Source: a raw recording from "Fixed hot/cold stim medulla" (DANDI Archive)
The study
The authors image live larval zebrafish by two-photon microscopy while the water flowing past them is warmed and cooled, to ask how neurons of the medulla represent hot and cold stimuli.

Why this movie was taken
It is one of many planes recorded one after another, each during its own run of the same temperature sequence; nobody chose it for what it shows. Fish 73 is 6 days old, nac -/-, Elavl3-H2B:GCaMP6s. The indicator sits in neuronal nuclei: each small spot is a nucleus, brighter when its neuron is active. One grey panel shows plane index 4, aimed at the medulla; neighbouring regions may be included. 171 frames cover 0-1068 s, each a 6.3 s average of 15 raw frames, so faster changes are blurred. Pixels are 0.893 µm. Contrast is fixed; motion and bleaching are uncorrected, the focus may drift, and the picture may be rotated or mirrored. Approximate temperatures: 25 °C at start; cooling 32-82 s to 20; warming in steps 82-225 s to 32, then about 31 until 312 s; cooling to 20.5 by 424 s, 19 by 504 s; warming to 24 by 553 s and, 631-667 s, to 30; about 31 until 736 s; cooling in stages to 19 by 973 s; warming to 27 by 1031 s, a brief dip to 26, then 27 at the end.

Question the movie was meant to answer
Does the fluorescence of nuclei in this plane change with water temperature, and if so, where and when?

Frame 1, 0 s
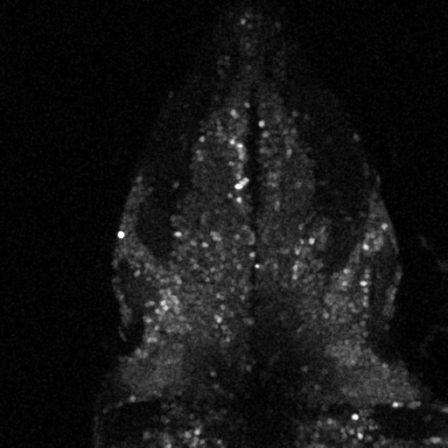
This is the hindbrain of a living larval zebrafish, held at about 25 °C before any temperature step. Two halves packed with neurons flank a dark midline. The tapering end is probably the caudal medulla heading toward the spinal cord, and the broad end probably reaches cerebellum and midbrain. Dark lateral pockets are probably neuropil, where axons and dendrites meet and the nuclear indicator leaves no signal.

From other work in larval zebrafish, trigeminal and spinal sensory neurons detect water temperature and pass it to hindbrain circuits, where some neurons follow heating, others cooling, and some the rate of change. These circuits help adjust swimming so the fish can leave unfavourable water. Firing lets calcium in; nuclear GCaMP6s reports it slowly, so each spot integrates activity over seconds. Cooling followed by warming will test which neurons follow either direction.

At baseline most nuclei are dim, so activity appears sparse. A few are bright: a short chain beside the midline in one half of the medulla, and scattered cells farther toward the broad end and along the lateral margins. These may be tonically active neurons or simply strong expressers; only change over time will tell. The halves differ, perhaps partly because the plane is tilted.

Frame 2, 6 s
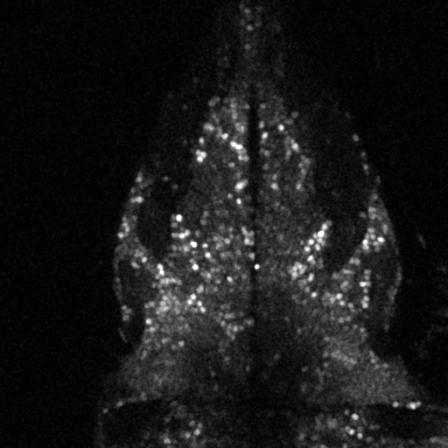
Many hindbrain neurons look more active than six seconds ago, but the water is still near 25 °C and cooling starts only at 32 s, so this is not a response to the programmed temperature change. Nuclei brighten on both sides of the midline: in a row beside each lateral neuropil pocket, along the outer edges of the medulla, and in the lateral margins. The near mirror-image pattern suggests a shared drive, perhaps a spontaneous swim attempt or arousal as laser scanning begins; neither is visible here.

A small focus shift is a serious alternative. The brightest nucleus on one lateral margin has faded, nuclei near the tapering end are rearranged, and a bright pair beside the midline has blurred together, while the midline spot and part of the medial chain persist. Some "new" cells have therefore probably just entered the plane. The first frame now looks like a poor baseline, and the sparse activity I inferred from it is doubtful.

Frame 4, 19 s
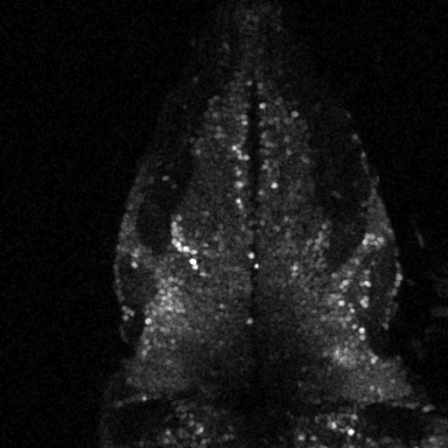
The burst of hindbrain activity is ending. Most nuclei that were bright at 6 s, in both halves of the medulla and along the lateral margins, have dimmed strongly by 13 s and further by 19 s. This stepwise fade fits slow calcium clearance and GCaMP6s decay after a brief shared event, perhaps a swim attempt, which could also have jolted the plane.

Not every neuron follows. In the half that holds the medial chain, a bright pair appears by 13 s, and by 19 s a curved row of nuclei beside the neuropil pocket is bright, while its counterpart across the midline has faded. This one-sided group probably has sustained or delayed firing that the burst switched on, though plane tilt could contribute. The medial chain and midline spot persist.

Activity is sparse again, but many of the bright nuclei are not the ones seen at 0 s, so the plane probably settled during the first frames and 19 s is the safer baseline. The water is still near 25 °C, so this is spontaneous activity that temperature responses must be distinguished from.

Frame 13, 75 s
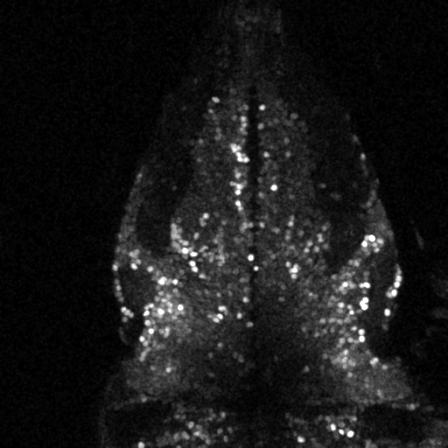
Cooling appears to recruit neurons on both sides of the hindbrain and in the midbrain. Soon after cooling begins, nuclei in the two lateral clusters near the broad end start to brighten. More join by 50 s, and by 75 s, near 21 °C, both clusters are crowded with bright nuclei, and the midbrain cells at the rostral border of the field have brightened too. This gradual rise fits neurons driven by falling or low temperature, with nuclear GCaMP6s accumulating the signal. A hold at one temperature would separate rate from level.

Nuclei along the lateral margins and several nearer the midline brighten mainly after 57–63 s, perhaps through a colder threshold or another spontaneous, movement-related burst. The medial chain and a few cells opposite it also strengthen. The one-sided curved row was bright before cooling and, apart from a few cells that dim, stays bright to 75 s, so its sustained firing is not cooling-driven, and cold does not switch it off.

The tissue slides about 1 µm in the plane as the water cools, so a parallel depth shift may bring some cells into focus; cold also slows indicator decay. The dimming cells of the row argue against a uniform brightness change.

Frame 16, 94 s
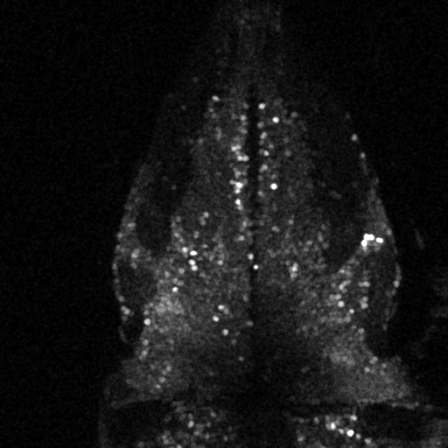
Most cold-recruited neurons are switching off as the water turns from cooling to warming. In both lateral clusters, nuclei begin to dim by 82–88 s, about when the water is coldest, and keep fading to 94 s; those along the lateral margins and in the midbrain fade too. Because nuclear GCaMP6s lags firing, their spiking probably fell before much warming had occurred. That favours sensitivity to falling temperature, or adaptation, over a steady cold signal, although the stated water temperatures are approximate.

The curved row on the medial-chain side also dims, losing almost half its signal between 82 and 94 s. It had stayed bright all through the cooling, so its firing does not follow warmth in any simple way.

A tight group at the caudal end of one lateral cluster, beside the neuropil pocket, behaves differently: it stays bright through 94 s, so these neurons probably keep firing. Meanwhile a row beside the midline, opposite the medial chain, is clearer by 88–94 s, and one nucleus in it turns bright. This row had already been strengthening while the water cooled, so a delayed cold response is more likely than a response to warming. The tissue slides back by nearly 1 µm as the water warms, so a depth change could contribute to these gains and losses.

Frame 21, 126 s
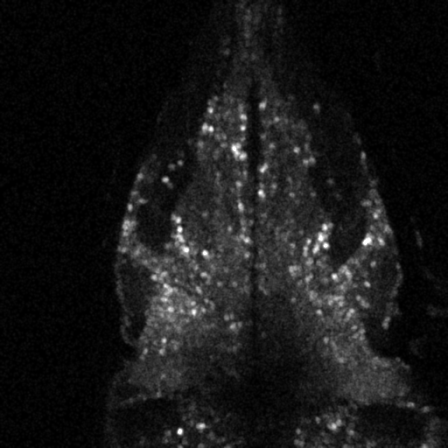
Warming first empties the rows and clusters, then an abrupt burst fills both sides of the hindbrain. Until 119 s, the lateral clusters and midbrain cells keep fading, to below the level they had at the same temperature before cooling, which suggests that warming suppresses them rather than just ending their drive. The sustained lateral group slowly weakens, and the curved row, bright since 19 s, is nearly dark by 107 s. By 126 s, nuclei brighten together in the rows beside both neuropil pockets, along the medullary edges and lateral margins, and in both lateral clusters.

This pattern resembles the 6 s event, so it is probably the same network being re-engaged, perhaps by a swim attempt that warming may have provoked. The row opposite the medial chain had begun to brighten faintly by 113–119 s, which hints at a gradual warming drive before the burst, though one trial cannot show this. Nuclei newly visible inside one pocket suggest the tissue shifted, so movement or focus explains part of the change.

The bright nucleus and row opposite the medial chain fade from 101 s as the water warms, as a delayed cold response would. A single nucleus between the opposite lateral cluster and the midline brightens only at 101–107 s, during the warming.

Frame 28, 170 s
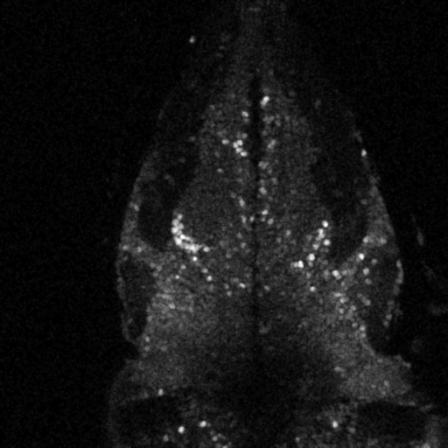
The shared burst ends while warming continues, but the neurons beside both neuropil pockets stay active. The burst peaks around 132 s, when a pair near the midline and a group in the lateral cluster across from it flare; most of these nuclei, with those along the medullary edges and lateral margins, fade by 151 s. That is the slow calcium clearance seen after the 6 s event, and it shows that warming alone does not hold this wider network active.

The curved row on the medial-chain side, relit by the burst, stays bright to 170 s. Its counterpart weakens by 144–151 s and recovers at 157–163 s, together with medullary-edge cells on the same side and a few nuclei inside the pocket, so a smaller shared episode or a jolt of the plane probably renewed it.

These rows may be warm-driven. However, the curved row also outlasted the burst at 25 °C, stayed bright through the first cooling and went dark in the first warming, so persistent firing switched on by a motor-like event explains it as well. Holding the water warm without another burst would help separate the two.

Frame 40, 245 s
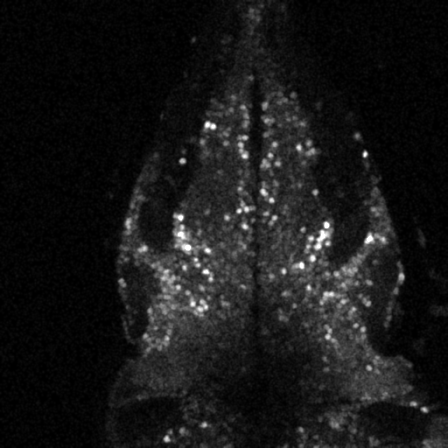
Neurons beside both neuropil pockets stay active through the rest of the warming and into the hold near 31–32 °C, while the wider hindbrain network fires in repeated episodes. At 182 s, nuclei smear into streaks, direct evidence that the tissue moved, and cells along the medullary edges brighten. A second, stronger episode at 207–214 s lights both rows and the medullary edges together. This strengthens the idea that the shared bursts accompany swim attempts, although displacement also brings other cells into the plane.

The curved row stays bright between episodes. Its counterpart rises and falls with them, losing about half its signal by 220 s, but does not go dark. With episodes this close together, persistent firing renewed by each one explains the rows as well as a sustained warm drive does.

By 245 s the edge nuclei brighten again, with more cells in both lateral clusters. Because the water is now nearly steady, this recruitment does not need ongoing warming; heat may make such episodes more likely. Otherwise the curved-row side cluster and the midbrain cells stay below their starting level. The medial chain nearly vanishes at 188–207 s, returns by 214–220 s and changes again at 245 s, probably partly through focus shifts.

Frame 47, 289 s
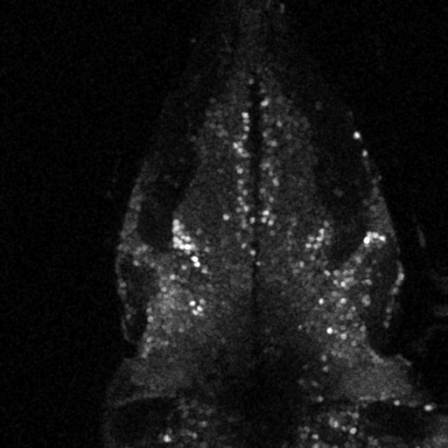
During the hold near 31 °C, the curved row on the medial-chain side remains active throughout, although its outline shifts. This supports persistent warm-associated firing, but cannot separate a temperature signal from activity renewed by movement. The opposite row is less secure: it is strong at 245, 264 and 283 s and weaker at 258 and 289 s.

The medullary-edge cells follow the same alternation. A bright pair is lost by 251 s, returns at 264 s, weakens at 276 s, returns at 283 s and is gone at 289 s, while the midline nuclei rearrange. Such abrupt, repeated losses are faster than I would expect from nuclear GCaMP6s clearance alone; the tissue probably moves between depths, perhaps with swim attempts. Correction: the edge-cell "bursts", including that at 245 s, may largely be nuclei entering the plane.

A compact group on the outer rim of the pocket beside the weaker row dims after 245 s, then brightens by 276 s and stays bright to 289 s despite these shifts. Renewed firing is plausible, but temperature is nearly steady, so it has no clear thermal trigger.

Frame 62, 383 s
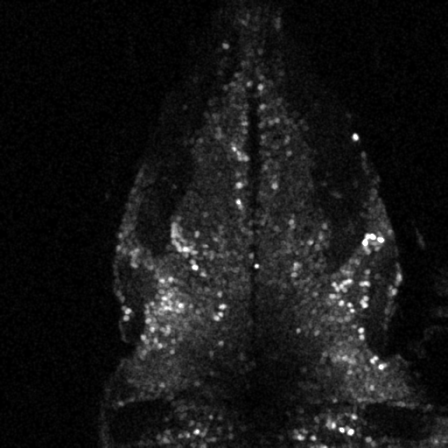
Cooling again recruits neurons in both lateral clusters, and with them the midbrain cells at the rostral border and the lateral margins. All change little through 339 s, begin to strengthen by 346–364 s, and are clearly bright by 383 s. This repeats the first cooling and makes a chance movement-related burst less likely. The water is only back near 25 °C, the baseline at which these clusters were dim, and the tissue lies at almost the same in-plane position as at about 30 s, yet the clusters are now roughly twice as bright. The neurons therefore probably respond to falling temperature, or to change relative to recent warmth, rather than to absolute cold.

The shared episodes recur at 295 and 320 s while the water is still warm, and none follows as it cools. The row opposite the medial chain peaks with the episode at 320 s and is much weaker from 339 s, as expected if it depends on those episodes or on warmth. Nuclei near the caudal end and midline also rearrange then, so a focus change contributes. The curved row on the medial-chain side dims only partly. The outer-rim group is active in the hold and strengthens further during cooling, so warmth alone does not explain its activity.

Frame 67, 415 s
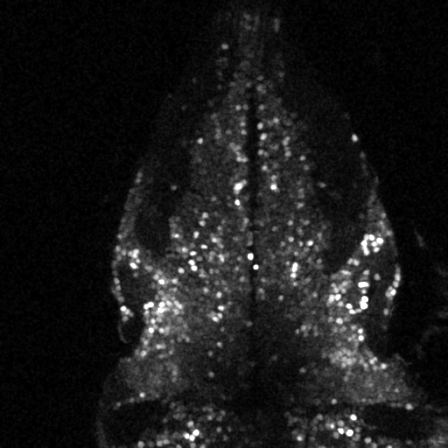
As the water cools toward about 21 °C, a second population joins the lateral clusters: scattered neurons between the neuropil pockets and the midline, on both sides. They begin to brighten by 396–402 s, are widespread at 408 s and largely persist at 415 s, and cells along the caudal midline follow. They reach half their rise about 20 s after the clusters, near 23 °C. In the first cooling, medial cells also joined late, near 22 °C, so the repeat favours a colder threshold, or slower integration of cooling, over a chance movement burst. The midbrain cells and lateral margins keep brightening too. Sharper nuclei by 408 s mean a focus shift may add cells, and cold slows indicator decay.

The curved row on the medial-chain side fades through 402–408 s, and its cells nearest the pocket are mostly lost by 415 s while neighbours brighten. In the first cooling this row stayed bright to about 20 °C, so cold alone does not silence it; firing may be running down with no shared episode since 320 s, or a depth change may have removed it. The outer-rim group strengthens again, and its counterpart across the midline brightens by 402 s, suggesting the cold recruits both sides there.

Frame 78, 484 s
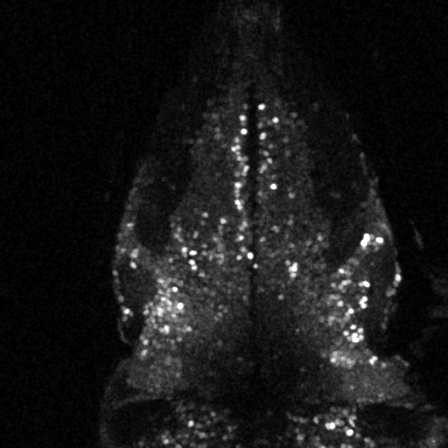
As cooling slows from about 20.5 toward 19 °C, part of the cold-recruited network relaxes although the water is still getting colder. The midbrain cells and lateral margins relax most, losing about half of their cooling response by 484 s. The clusters lose less, and many of their nuclei stay bright. The scattered neurons between the neuropil pockets and the midline differ by side: those on the medial-chain side peak at 446 s and then lose about a third of their response, while those opposite hold nearly steady. This suggests adaptation, or a drive that follows cooling rate, in some cells and a maintained cold signal in others.

The most persistent are a tight group beside the pocket on the medial-chain side and a small group across the midline, with the midline spot. The outer-rim group remains bright but weakens.

The medial chain meanwhile becomes brighter and more continuous, several cells opposite it stay bright, and a compact knot appears in the lateral cluster on that opposite side by about 459 s. Both chains also rose late in the first cooling, so late cold recruitment is likely. Nuclei near the caudal tip vanish over the same interval, so slow depth drift probably contributes to these gains and to some of the losses.

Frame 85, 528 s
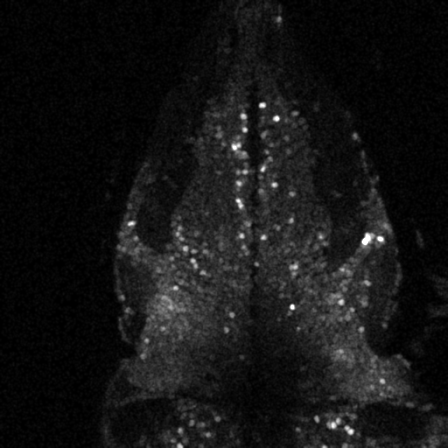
Warming switches off most of the cold-recruited network. Both lateral clusters stay crowded with bright nuclei through 503 s, near 19 °C, then dim by 515 s, just after warming begins, and are nearly dark by 528 s. The scattered cells beside the midline, the lateral margins and the midbrain cells fall over the same 25 s. Adaptation or cooling rate alone cannot explain these cells; many hold a sustained cold signal. Yet they are now dark near 21–22 °C, colder than when cooling recruited them and dimmer than before any cooling, so direction of change probably also matters. The compact knot is lost abruptly between 503 and 515 s, and one midline nucleus by 521 s, so a depth shift probably contributes.

The tight group beside the medial-chain-side pocket, the group across the midline and both midline chains fade more gradually, supporting sustained cold drive. The outer-rim group fades slowest and is still bright, so its activity lags temperature or does not simply follow cold.

Meanwhile a nucleus between the opposite lateral cluster and the midline, dark until 515 s, brightens steeply from 521 to 528 s, with a weaker pair across the midline. It lies where a single nucleus brightened briefly at 101–107 s, in the first warming, so it is a candidate for responding to warming out of the cold.

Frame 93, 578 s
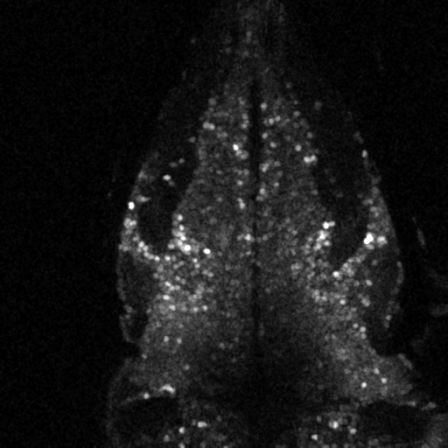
The hindbrain stays quiet while the water warms to 24 °C and then holds there, until an abrupt shared burst at 578 s. Up to 572 s, both lateral clusters remain dim and the rows beside the neuropil pockets stay nearly dark, although the water has warmed by about 5 °C. By the next frame, both rows, parts of both clusters and cells along the medullary edges brighten together. With the water nearly steady, this looks like the 6 s and 126 s events, probably a spontaneous arousal or swim attempt. Nuclei newly visible inside one pocket indicate tissue displacement, which explains part of the gain. Some cluster cells can therefore be recruited without cooling.

The candidate warming nucleus between the opposite cluster and the midline stays bright through 547 s, dims at 553 s as warming ends, and is dark by 559 s. This fits a response to rising temperature rather than warmth itself; the tissue barely moved in the plane between 553 and 559 s, which makes drift a less likely cause of its loss. The outer-rim group dims to about a third of its former signal by 565 s and returns with the burst.

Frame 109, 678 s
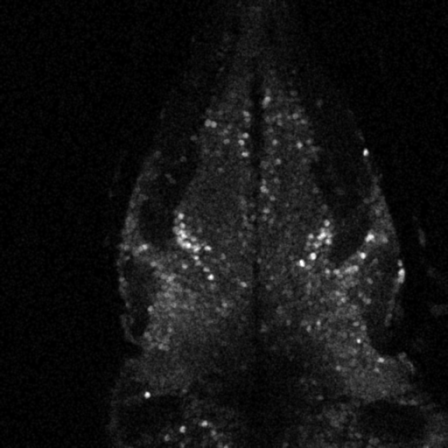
The rows beside the neuropil pockets follow the shared bursts, before and during warming. By 597 s the burst has ended in the lateral clusters and medullary edges, but the curved row on the medial-chain side stays bright at a steady 24–25 °C until about 628 s. As after the 6 s event, it fires without heating, so warmth is not necessary; persistent, probably movement-related firing is likely. It then fades through 635–641 s, as warming starts. The opposite row settles at a lower level that holds from 597 to 647 s, before and into the warming.

At 653 s both rows brighten, but so do cells along the medullary edges and inside one pocket, and again at 672 s. Warming to 30 °C is therefore accompanied by new shared episodes, probably swim attempts. Between them, at 660–666 s, both rows stay brighter than at 647 s, so a local warming drive is possible, but firing left over from the episode explains this too. The outer-rim group, dim since the burst, reappears at 647–653 s and is lost again by 666 s, which looks like a depth shift.

The lateral clusters and midbrain cells sink to their lowest levels so far, as expected if warming suppresses the cooling-driven cells. The midline chains thin as well. The tissue slides about 2 µm in the plane during this warming, so depth contributes to all these changes.

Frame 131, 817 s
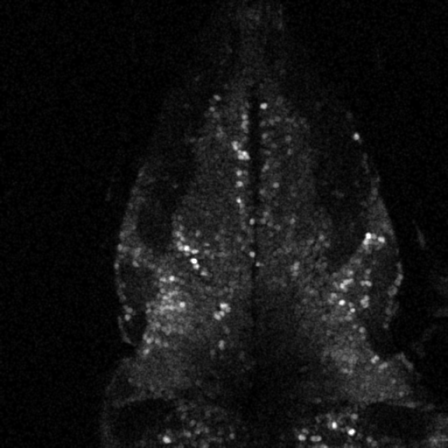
The network is switching from a warm-associated to a cooling-associated pattern for the second time. Both rows beside the neuropil pockets are active through the hold near 31 °C, while cells along the medullary edges flare repeatedly, most strongly at 691 s, as in the first warm hold. The opposite row rises and falls with these episodes; the curved row holds up better between them. After cooling starts at 736 s, the row opposite the medial chain weakens by 766–779 s, brightens once more in a last shared episode at 792 s, and is nearly lost by 817 s. The curved row fades more slowly and keeps a few bright cells at its rostral, medial end. This fits rows sustained by frequent episodes, with or without an added warm drive.

The midbrain cells and the margin on the medial-chain side brighten from about 754–779 s. Bright nuclei also return to the lateral clusters, steadily on the curved-row side, where a compact group lights up medial to the cluster, but only patchily on the other side. This third recruitment begins while the water is still warm, favouring falling temperature over absolute cold as the trigger, although it is weaker than the earlier ones.

The medial chain partly recovered by 704–722 s during the hold, so warmth alone did not cause its thinning. Later midline changes and new bright cells at the broad end probably include drift.

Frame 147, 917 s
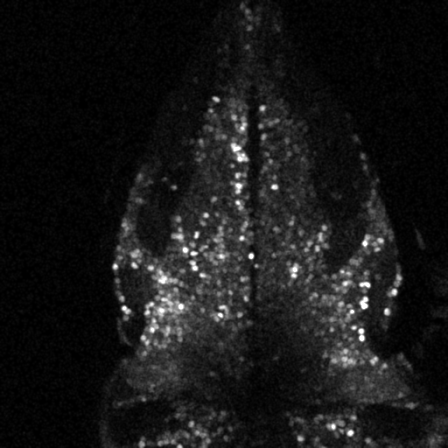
Further cooling recruits the wider hindbrain network and the midbrain for a third time, in two steps. The early response does not grow steadily: through 836–867 s the lateral clusters fade slightly and the compact group medial to one cluster nearly disappears, while the midbrain cells level off. That fits adaptation, or a pause between cooling stages, although a displacement at 867 s contributes. From 880–886 s both clusters strengthen again, and by 898–917 s scattered neurons between the neuropil pockets and the midline join, more densely on the medial-chain side, along with the lateral margins, the midbrain cells and both midline chains.

This late medial recruitment matches both earlier coolings, and its build-up over about 30 s differs from the abrupt shared bursts. It therefore probably reflects continuing cooling, or a colder threshold. Sharper nuclei and new cells at the caudal tip suggest a focus shift adds some, and cold slows indicator decay.

Correction: bright cells persist in the curved row and nuclei along the opposite pocket brighten too, so these regions are not purely warm-driven; they probably mix response types.

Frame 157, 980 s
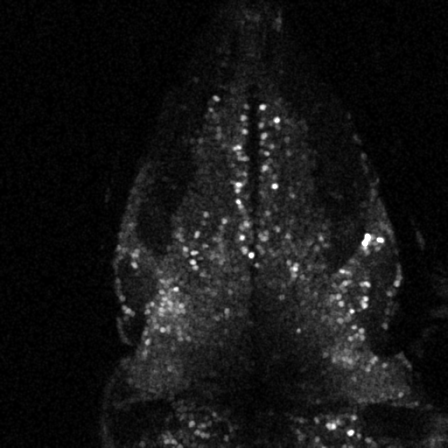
The cold-recruited network partly relaxes while the water is still cooling toward 19 °C, then shuts down as warming begins. Scattered neurons on the medial-chain side, between the neuropil pocket and the midline, stay bright to 949 s and lose about half their response by 961–967 s; those on the opposite side peak at 949 s and fall only slightly. The lateral margins and midbrain cells also sag, and the clusters lose the least. This repeat supports adaptation, or a drive that follows cooling rate, in some cells rather than one steady cold signal in all. Many cluster nuclei stay bright to 974 s and dim clearly by 980 s, just after warming begins, which again suggests sustained cold drive in some of these cells.

The tight group beside the medial-chain-side pocket and the small group across the midline persist, weakening only late, and the outer-rim group strengthens until about 942–955 s. These remain candidates for encoding maintained cold.

The nuclei opposite the medial chain brighten further from 930–961 s, as the water nears its coldest. They did the same in both earlier coolings, so this row is a late cold responder. Nuclei at the caudal tip disappear early and the clusters look hazier at 980 s, so focus drift probably contributes.

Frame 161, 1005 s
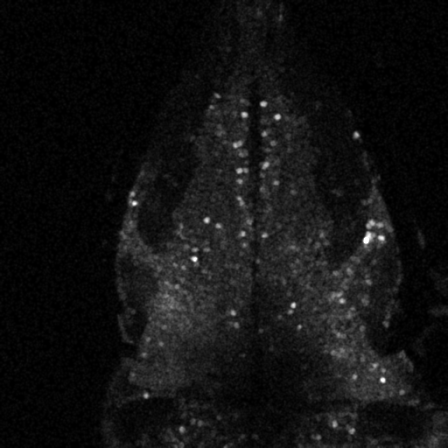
Warming is shutting down the cold-recruited network for the third time. Nuclei in both lateral clusters and the midbrain fade stepwise from 980 s, and by 1005 s, near 24 °C, few stand out on the medial-chain side, while the opposite cluster is much thinner. The tight group beside the medial-chain-side pocket and the small group across the midline fade more slowly, mostly by 999–1005 s, and the midline chains later still. This repeats the order seen in the second warming and supports sustained cold drive with slow calcium clearance.

As they fade, other cells brighten from about 999 s: nuclei on both lateral margins, and small groups flanking the midline toward the broad end. One of these is the nucleus between the opposite cluster and the midline that lit up during the second warming; its repeat at the same place, again only once the water is warming from the cold, strengthens the case for a warming response. The midline spot vanishes abruptly by 993 s, and one nucleus in the fading tight group suddenly flares at 1005 s, so a depth shift may still contribute.

The outer-rim group outlasts the others but has dimmed by more than a third by 1005 s, as it did in the earlier warmings, so it lags the cold rather than ignoring temperature.

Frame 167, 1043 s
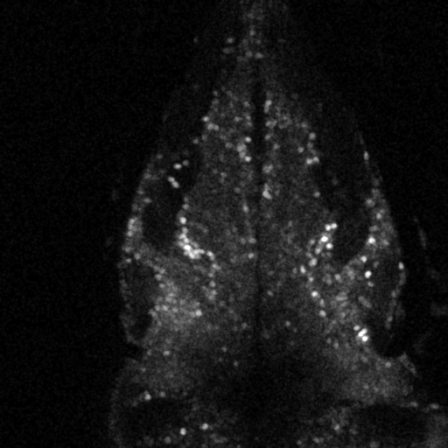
Neurons beside both neuropil pockets come on again during warming, mostly together with shared episodes. A few nuclei in both rows show faintly by 1018 s, near 26 °C, but the clear brightening comes at 1024 s, when medullary-edge cells brighten in the same frame. The edge cells and the curved row then fade by 1030 s, while several nuclei of the opposite row remain visible through 1030–1037 s. The faint early onset resembles 113–119 s and leaves room for a weak local warming drive, but most of the rise belongs to the shared network.

At 1043 s the edge cells return abruptly with both rows, the lateral margins and parts of the lateral clusters, including a compact knot. This is probably the arousal or swim-related network again; a trigger from the brief dip to 26 °C is possible but unproven. Nuclei appearing inside one pocket and at the caudal tip, and a jump of about 2 µm in the plane, show that the tissue moved, which explains some of the gain.

The nucleus between the opposite cluster and the midline fades from 1005 s and is dark by 1018 s, as the fast part of the warming ends. It did the same when the second warming stopped, which fits a response to rising temperature rather than warmth. The outer-rim group shrinks from 1011 s.

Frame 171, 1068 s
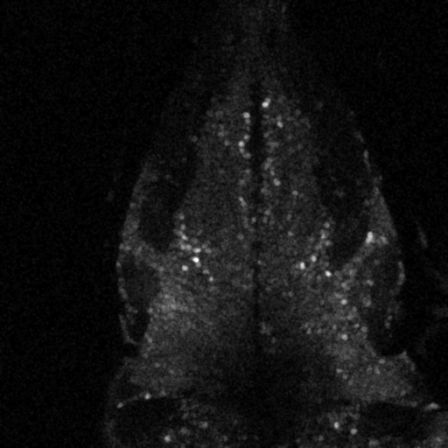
The wider burst shuts down quickly while the water stays near 26–27 °C, and the neurons beside both neuropil pockets fall silent more slowly. Medullary-edge cells and nuclei inside one pocket are mostly lost by 1049 s, too abruptly for calcium clearance alone, so the tissue probably settled back after a movement. The compact knot fades by 1055 s. Both rows dim progressively from 1049 to 1068 s but remain visible, which fits slow clearance or weak persistent firing. Their rostral, medial cells hold up best.

The midline chains sharpen on both sides as the burst ends, then thin by 1068 s. At 1068 s the outer-rim group returns and scattered cells appear in the cluster on that side, with no thermal trigger, so focus drift is likely.

Across the run, recruitment of the lateral clusters and the midbrain cells during all three coolings is the strongest temperature response. The rows brighten in warm water mainly with shared episodes, so a warming drive of their own remains unproven.

